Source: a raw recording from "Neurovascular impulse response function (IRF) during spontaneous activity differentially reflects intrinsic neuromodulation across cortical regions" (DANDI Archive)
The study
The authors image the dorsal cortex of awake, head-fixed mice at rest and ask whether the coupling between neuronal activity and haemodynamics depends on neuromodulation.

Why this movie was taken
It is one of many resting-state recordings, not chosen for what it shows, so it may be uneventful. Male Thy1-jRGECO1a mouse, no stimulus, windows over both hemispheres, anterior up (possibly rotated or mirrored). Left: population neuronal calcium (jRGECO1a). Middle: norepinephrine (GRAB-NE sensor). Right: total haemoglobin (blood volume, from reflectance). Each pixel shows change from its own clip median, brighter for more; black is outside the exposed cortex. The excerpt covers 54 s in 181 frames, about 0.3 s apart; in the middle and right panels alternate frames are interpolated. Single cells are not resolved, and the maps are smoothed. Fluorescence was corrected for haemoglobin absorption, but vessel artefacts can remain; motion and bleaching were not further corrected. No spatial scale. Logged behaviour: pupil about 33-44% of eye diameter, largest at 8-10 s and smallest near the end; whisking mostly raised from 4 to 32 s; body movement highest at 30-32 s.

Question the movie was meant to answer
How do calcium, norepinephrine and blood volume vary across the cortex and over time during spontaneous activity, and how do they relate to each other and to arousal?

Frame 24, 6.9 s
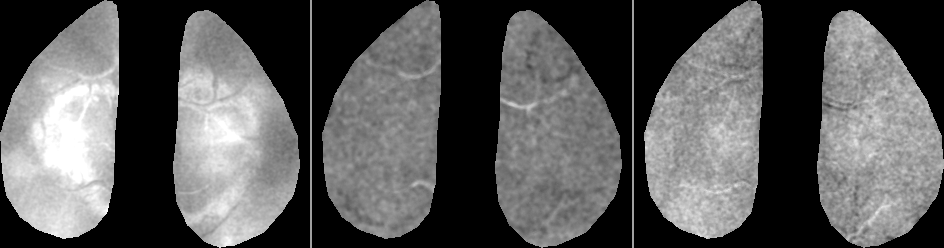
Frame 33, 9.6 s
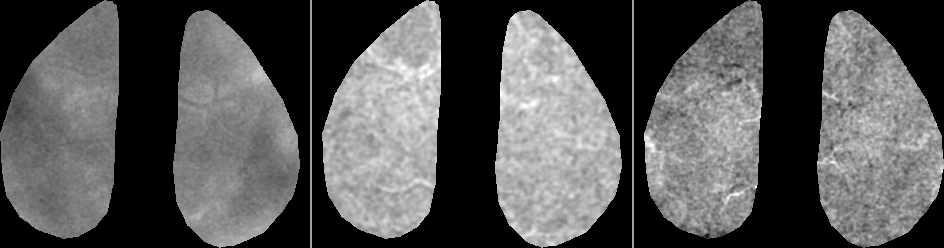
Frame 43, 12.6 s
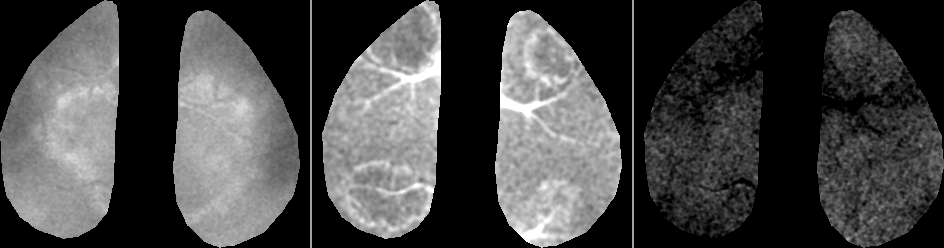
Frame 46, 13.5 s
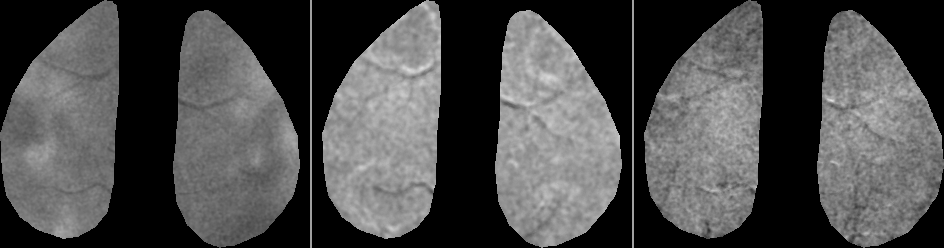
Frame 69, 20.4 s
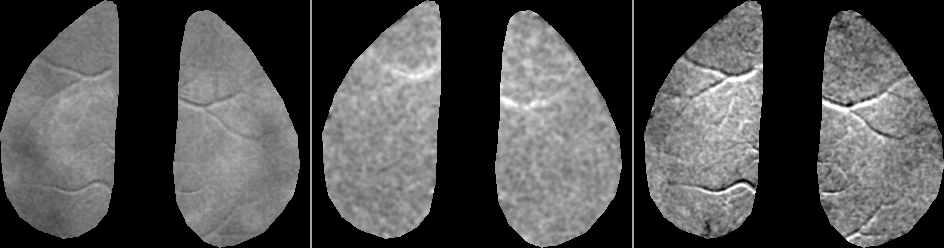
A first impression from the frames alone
Selected surface vessels appear to switch slowly from low to high blood volume late in the clip. Seen: the posterior fan is darker than nearby tissue at 3.0, 4.5 and 15.3 s. It is brighter at 39.9-40.2, 43.2, 44.1, 49.2-49.5, 50.7 and 54.0 s. Short segments near the anterior branch points are also bright at 44.7, 46.2, 49.5, 52.2 and 54.0 s, including when surrounding mid-cortex is low (46.2, 54.0 s). At 39.9-40.2 s the fan brightens without an obvious dark partner edge, which favours a change in content or calibre over displacement. Known: noradrenergic tone can constrict arterioles. Inference: these vessels may dilate slowly as norepinephrine and arousal fall after about 34 s, a component hidden by the fast global swings. Slow brain drift, or one slow vasomotion cycle, is also possible.

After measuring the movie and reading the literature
Some brain surface vessels slowly gain blood signal
In one 54-second recording of a resting mouse, a fan of surface vessels at the back of the brain slowly showed more blood while two nearby vessels showed less; a second recording of the same mouse shows a partly matching pattern that turns over around one burst of arousal, but what causes it is untested.

The first reader saw fine posterior vessels, and pieces of large anterior vessels, turn from dark to bright, and proposed dilation as norepinephrine and arousal fall. The cause cannot be tested here: it needs separate oxy- and deoxyhaemoglobin, vessel width and long recordings, and only one mouse (two 54-s clips) shows these vessels.

The brightening itself is real. Apart from fast vertical brain motion, the largest local pattern in the blood-volume panel is a drift on the fan, the branch points and a thin left vessel. Fan contrast climbs from -0.35 to +0.45 uM, with the last part held out from the mask. It is there without spatial filtering (fan +1.20 uM, surround +0.22) and after motion regression, and the main fan vessel changes as a single peak, unlike a shift. The anterior spots are less secure, because motion dominates their raw contrast.

Two corrections: the rise is a gradual ramp, not a late switch, and two other vessels fall while the fan rises.

A second clip of this mouse matches in part. The map grows between 0-10 and 20-27 s (r=0.43) and is opposite across one arousal and hyperaemia event (r=-0.54; shifted maps at most 0.10). But only 3 of 5 named vessels reverse, the brain's position also shifts by about one SD, fan profiles there have unequal flanks, and six-second maps show the turn starting before the pupil peak. Within the main clip, first- and second-half change maps correlate only 0.125, and opposed vessels are barely anticorrelated once trends are removed (-0.12, -0.07). A fixed exchange between drainage routes is therefore a lead, not a result.

The fan is probably venous, which is inference: it converges, runs straight and is absent from the arterial-looking network lit by hyperaemia. The norepinephrine reading has little support: with trends removed the fan correlates 0.07 with pupil and 0.02 with norepinephrine, and -0.11 with pupil in the second clip. Slow vessel trends occur in 6 of 6 clips, including one without a pupil trend, so the time course is ordinary; a 54-s excerpt of slow wander could look like this ramp.

The record describes coupling by region, not vessels; the full paper was not found. The nearest paper opened reports a fast fall of HbT in draining and meningeal veins at locomotion onset (PMC11931294). What remains new is slow, two-signed change among neighbouring surface vessels at rest, in one mouse.

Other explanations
1. Arteriolar dilation as norepinephrine falls (first reader). For: fan versus pupil r=-0.82. Against: pupil and time are confounded (r=-0.86); detrended r 0.07 with pupil and 0.02 with NE; the rise starts before 34 s; r=-0.11 with pupil in 770; fan absent from the arterial-looking map; neighbours fall. Not excluded, since one slow decline in 54 s has no independent repeats. About 8%.
2. Displacement, defocus or window-brain movement. Against in the main clip: single peak, motion PC1 r=0.06 with time, drift survives motion regression. For in 770: position shift and unequal flanks. About 12% for the main clip, 40% as a contributor to the 770 reversal.
3. Oxygenation or path-length crosstalk into two-wavelength HbT. Needs HbO and HbR, not supplied: cannot be run. About 25%.
4. Ordinary slow vascular drift unrelated to state. Linear trend takes 24% of slow variance here and 16-22% in the other 5 clips, including one with pupil-time r=0.01. About 50% for timing.
5. One slow vasomotion cycle: rise exceeds 40 s, slower than the 0.05-0.25 Hz band. About 5%.

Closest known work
Nearest opened: PMC11931294 (passages): in awake mice, HbT falls early in large midline draining veins and meningeal veins at locomotion onset while whisker-barrel vessels rise; offered as 'space-saving'. Same: reflectance HbT, vessel classes moving apart, PCA, awake mouse. Different: 2343 events in 40 mice, locked to locomotion over seconds; here one mouse, tens of seconds at rest. Left as new, and only as a lead: slow two-signed HbT change in neighbouring surface vessels at rest.
PMC11177117 (opened): methods only.
Abstract only: PMC12361817 (vasomotion 0.05-0.25 Hz, arterial-wall origin), PMC4181491 (most dural vessels constrict during locomotion), PMC7556878 (locomotion dilates arteries).
Ten searches, open PMC only.

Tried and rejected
Tests that cannot be run here: HbO/HbR split, vessel type by oxygenation, vessel width, flow, registered raw reflectance, long-run coupling to pupil or NE.
Step model: rejected. Rigid motion as cause of the main-clip fan ramp: rejected. Matching drift in calcium or GRAB: none (slope-map r 0.13 and -0.14), though haemoglobin correction weakens this test. Pupil or NE tracking after detrending: none for the fan. Arousal-specific drift across clips: not shown. A sharp map reversal at the event: not shown; 6-s epoch maps match positively up to about 18 s (0.26, 0.30, 0.19), are weakly negative from 24 to 42 s (-0.14, -0.13, -0.21) and are -0.00 after, so the turn begins before the pupil peak.
Could processing make it? Per-pixel median subtraction sets the dark-to-bright zero point but not the trend; high-pass filtering is excluded by the raw values; interpolation and smoothing act over less than a second and a few pixels. The 54-s excerpt could make part of a slow wander look like a ramp: not excluded. Saturation at most 5.5% black and 1.8% white in any frame.

